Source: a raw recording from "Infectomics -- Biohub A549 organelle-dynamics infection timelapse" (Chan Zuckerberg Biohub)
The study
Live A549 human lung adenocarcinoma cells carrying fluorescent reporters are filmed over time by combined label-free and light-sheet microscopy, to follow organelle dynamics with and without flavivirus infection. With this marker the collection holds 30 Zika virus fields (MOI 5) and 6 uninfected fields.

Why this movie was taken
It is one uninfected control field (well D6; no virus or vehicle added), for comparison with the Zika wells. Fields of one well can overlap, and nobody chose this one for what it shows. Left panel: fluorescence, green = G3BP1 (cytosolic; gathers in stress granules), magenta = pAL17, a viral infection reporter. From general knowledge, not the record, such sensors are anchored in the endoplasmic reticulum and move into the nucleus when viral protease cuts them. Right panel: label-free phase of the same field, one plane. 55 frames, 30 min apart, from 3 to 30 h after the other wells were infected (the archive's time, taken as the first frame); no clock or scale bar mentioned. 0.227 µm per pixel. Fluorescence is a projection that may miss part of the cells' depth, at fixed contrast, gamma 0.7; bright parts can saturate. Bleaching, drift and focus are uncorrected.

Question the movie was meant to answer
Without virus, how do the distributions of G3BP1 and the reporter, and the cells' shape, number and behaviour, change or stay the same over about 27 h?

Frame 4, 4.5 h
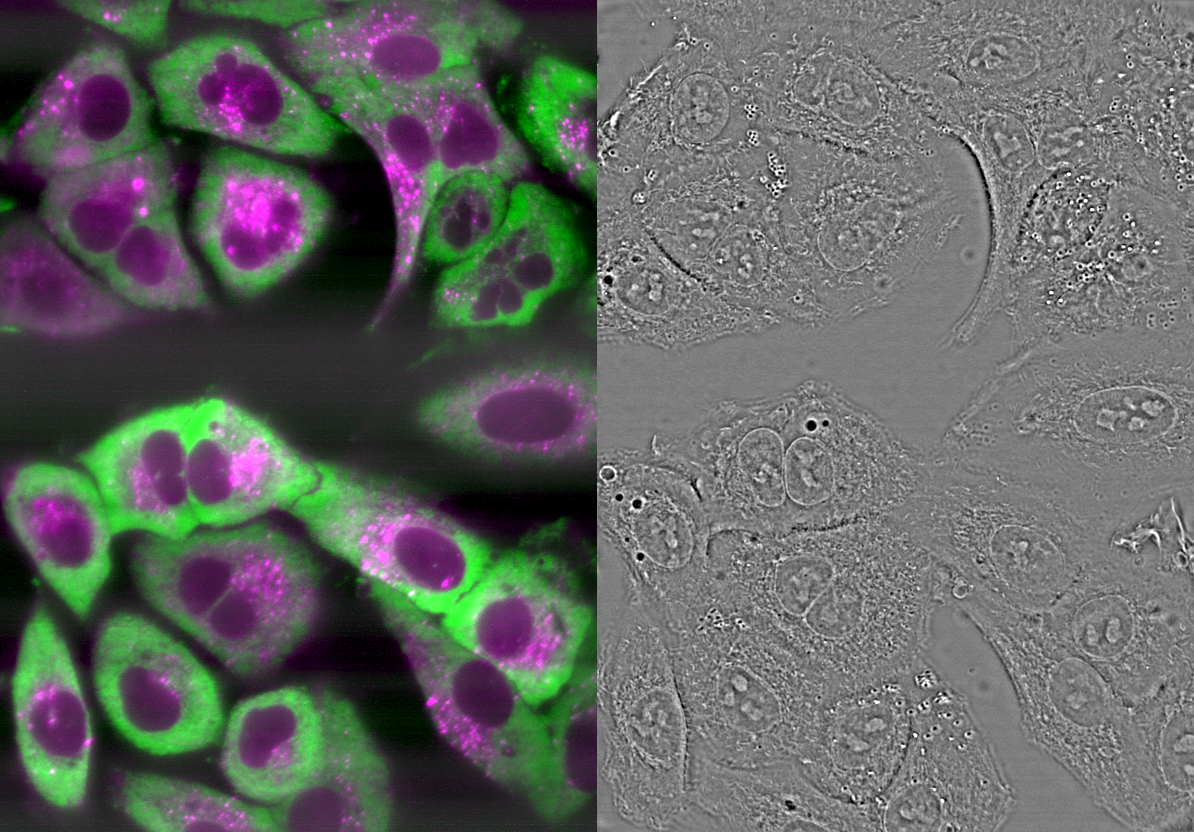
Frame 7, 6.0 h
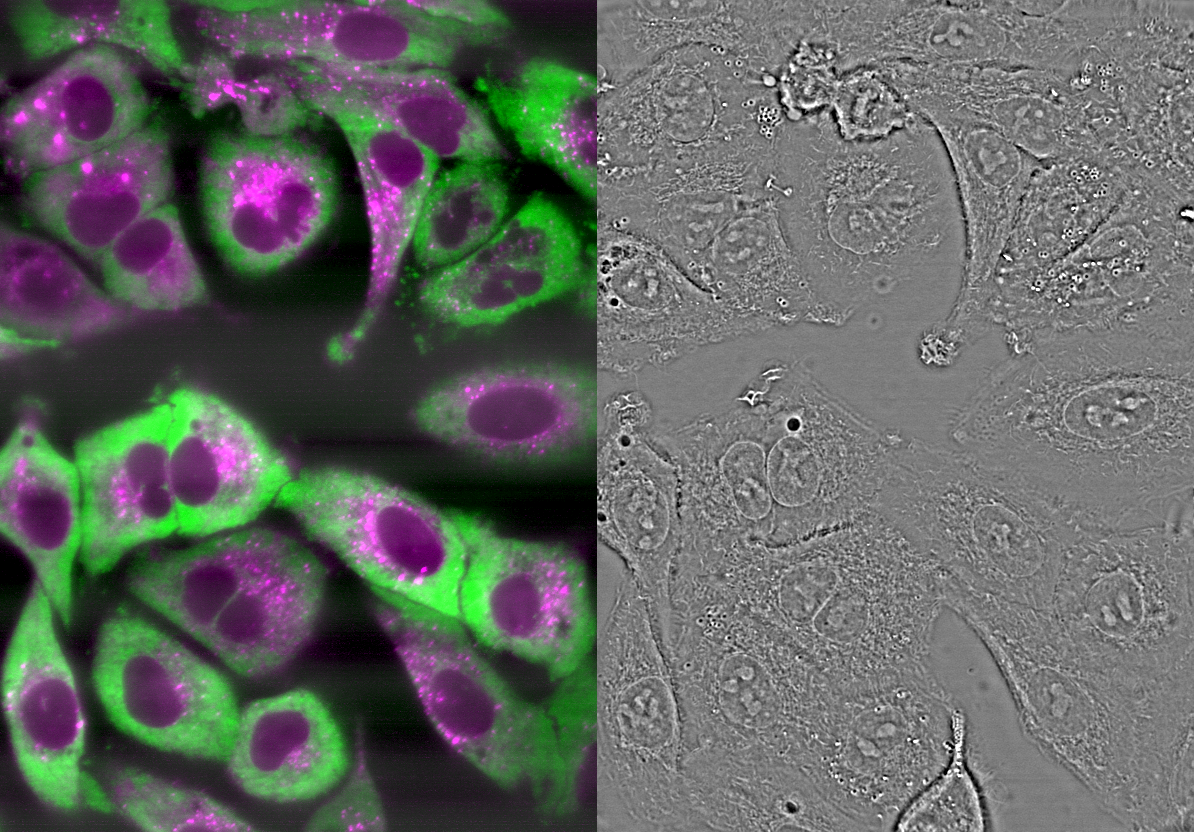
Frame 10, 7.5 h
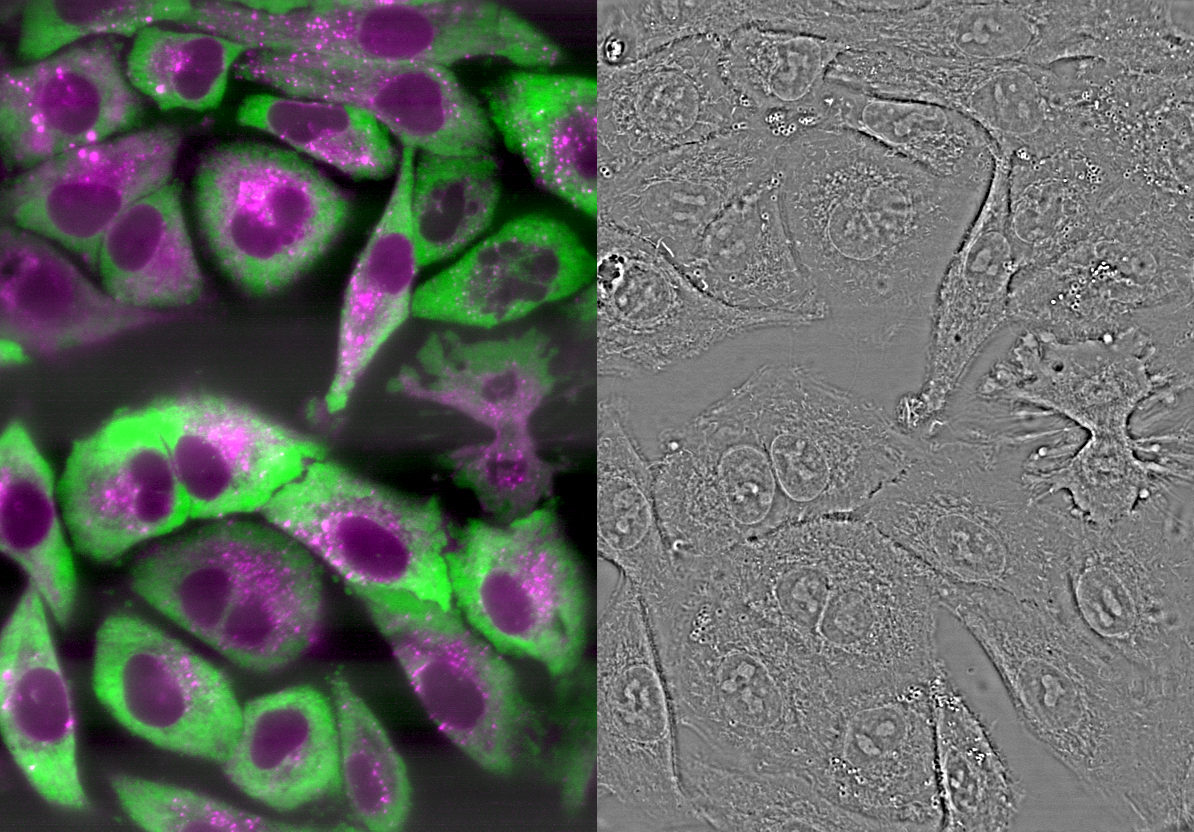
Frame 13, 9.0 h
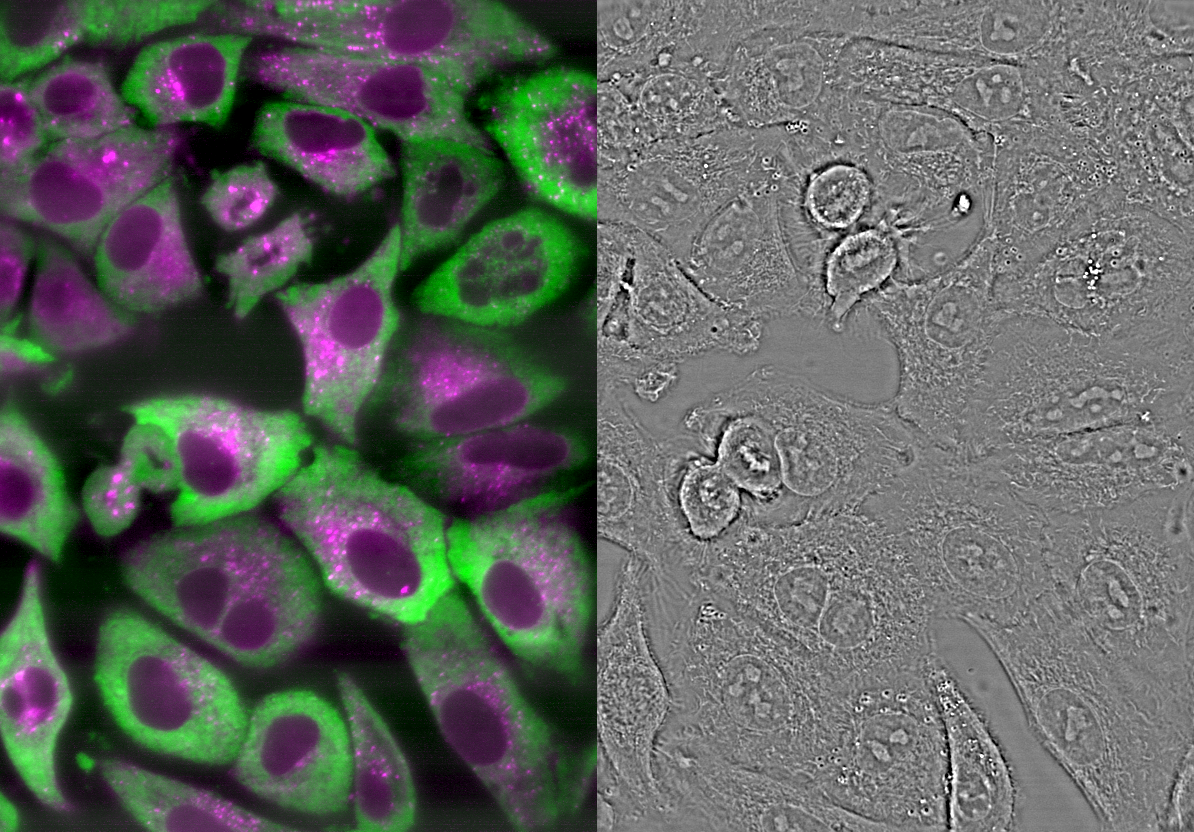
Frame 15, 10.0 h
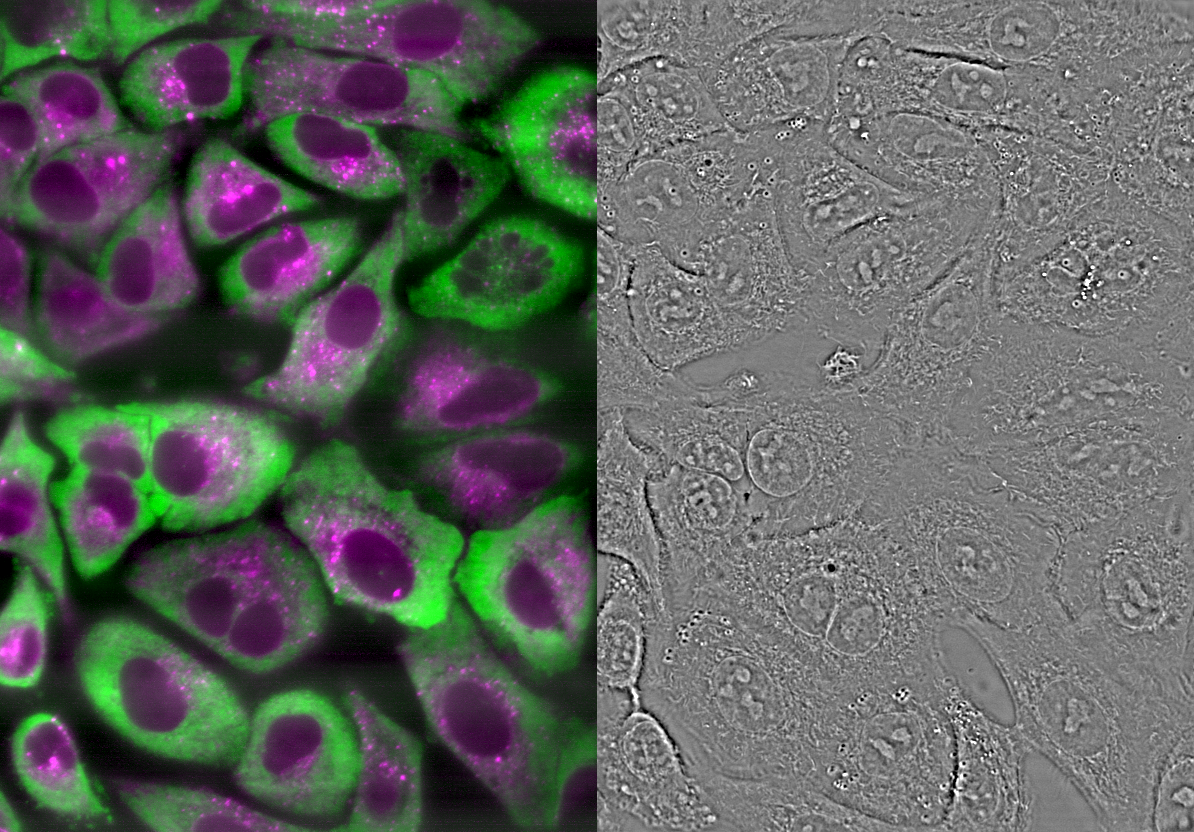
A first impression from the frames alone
Whole cell cycles can be followed: late divisions are mostly second-generation, and sister timing ranges from nearly synchronous to about 7 h apart. The notes treat the late divisions as a burst of unrelated cells. Following nuclei by eye through the sheets, both upper-edge sisters born at about 6.0 h appear to divide again at 29.0-30.0 h, within about half an hour to an hour of each other, although they are separated and have different neighbours. The sisters born at about 7.5 h appear to be the weakly labelled cell dividing at 27.0-27.5 h and the large right-hand cell dividing at 29.5-30.0 h. The sisters born at 3.5 h appear to differ more: the left one is probably the large left cell dividing near 22.5 h, while the other rounds only at 30.0 h. Cycles would then be roughly 19 to 26.5 h. Sister cells are known to share cycle timing through inherited mitogen and p53 or cyclin state; here that similarity seems to vary by family. It also suggests that the final cluster of mitoses partly echoes early ones, so crowding had not stopped cycling. Track links at 30 min spacing are an inference.

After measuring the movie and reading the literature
Followed sister cells divide together or hours apart
In one film of uninfected lung cancer cells, three pairs of sister cells could be followed from birth to their own next division, and the two sisters divided about half an hour, under three hours or seven and a half hours apart, which is within the spread already measured in other cultured cells.

The test that the sister-similarity claim needs, tracking of every nucleus with allowance for cells that do not divide, was not done. The small version that could be run came out against it: the three sister pairs differ by 3.58 h on average, the twelve non-sister pairs of the same six cells by 3.38 h, and 9 of 15 possible pairings do as well (P = 0.60). Even perfect matching could not have gone below 0.067.

What is seen is the lineage itself. All six daughters of the three claimed families can be followed to the mitoses the first reader named. An automatic tracker run both ways ended on the right nucleus for all six, but failed on one of ten tracks and had weak steps in others, so the links rest mainly on continuous views. The family born about 3.25 h has one daughter in mitosis at 22.5 h and the other rounding at 30.0 h, where the film stops. The family born at 6.0 h divides at 29.5 and 30.0 h, that born at 7.5 h at about 27.25 and 30.0 h. A fourth, missed, family was born at 9.0 h: one daughter enters mitosis at 27.0 h, after 18 h, and its sister is undivided near 27.5 h before being lost at the edge. Both daughters of a fifth stay undivided for over 21 h.

'Mostly second-generation' holds only late: 6 of 8 mitoses from 27 h have a filmed birth, but 1 of 3 at 22.5 h. That echo is close to inevitable, since births at 3-9 h plus an ordinary cycle near 20 h fall in the last hours. These cells had not stopped cycling; nothing more can be said about crowding.

The raw data shape the result. Frames are 30 min apart, cells leaving the field are lost, and the end at 30 h hides longer cycles. Projection could confuse overlapping nuclei, but single-plane phase shows the late divisions of two families independently.

One field without detected overlap gives one further closed pair, dividing within about half an hour after about 20 h; the wide split was not found again. All fields are from one well, and no infected lineage was tested. No reporter of mitogen, p53 or cyclin state is present, so cause is untested.

The nearest paper opened measured 85 leukaemia sister pairs, differing by 2.3 +/- 2.7 h with an exponential-like spread; 80 colon cancer pairs correlate at 0.73; A549 controls double in 19 h. The 7.5 h pair lies in the tail of that spread. What remains is a correct lineage annotation of a control, not a new finding.

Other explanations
1. Sister similarity is a stable family trait. For: differences of 0.5, 2.75 and 7.5 h. Against: one pair per family cannot separate a trait from scatter; P = 0.60. About 0.07.
2. Mislinked tracks. For: 30 min spacing, crowding, low tracker scores at some steps. Against: continuous views and strips for all six. About 0.05 that any of the six is wrong.
3. Inherited mitogen, p53 or cyclin state. No reporter is present; neither supported nor excluded.
4. The end of the movie makes the result. Both B cells are seen to divide, so the events are real; but the 30 h cut-off hides cycles over 24 h for births at 6.0 h and over 22.5 h for births at 7.5 h, so the sample favours short cycles and small differences. A real bias, not an explanation of the events.
5. A late burst driven by surroundings. Against: the six late dividing cells have births spread over 3.25-9.0 h. Not excluded; about 0.05.
6. Projection. Overlapping nuclei could confuse a link, but the single-plane phase panel independently shows rounding and splitting for B and D.

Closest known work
Nearest: PMC6303304 (opened, passages): leukaemia cells, cycle 19.7 +/- 2.6 h, sister difference 2.3 +/- 2.7 h over 85 pairs, exponential-like, sister r = 0.85 versus 0.25 for random pairs. Same measurement with power; other cell type. What is left as new is only a handful of A549 sister intervals from this archive.
PMC6299096 (opened, passages): colon cancer cells, sister correlation 0.73 over 80 pairs before drug. Same question; other cell type.
PMC6039982 (opened, passages): A549 single-cell pedigrees under yessotoxin, control doubling time 19 h, similarity between sister subtrees and death modes. Same cell line; controls filmed for 26 h only; the passages read give no untreated sister-timing figure.
PMC6423720 (opening in a check, not opened): cell cycle phases as uncoupled, memoryless steps; background.

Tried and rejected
Not done: tracking every nucleus in all uninfected fields with censoring, the test that the sister-similarity claim needs; too few closed families were recovered. Template tracking in 0006 and 0002 lost cells at mitosis or edges, so only lineages re-read by eye were kept; daughters R2, S1 and G2 were not resolved. S2 (born about 6.5 h, rounds about 28.5 h) is tentative because its sister is unclear. The giant top-right cell was rejected as a division. A statistic including family E was discarded because the sister's value was a stand-in. A search for p53/cyclin inheritance in siblings returned nothing on sister timing.

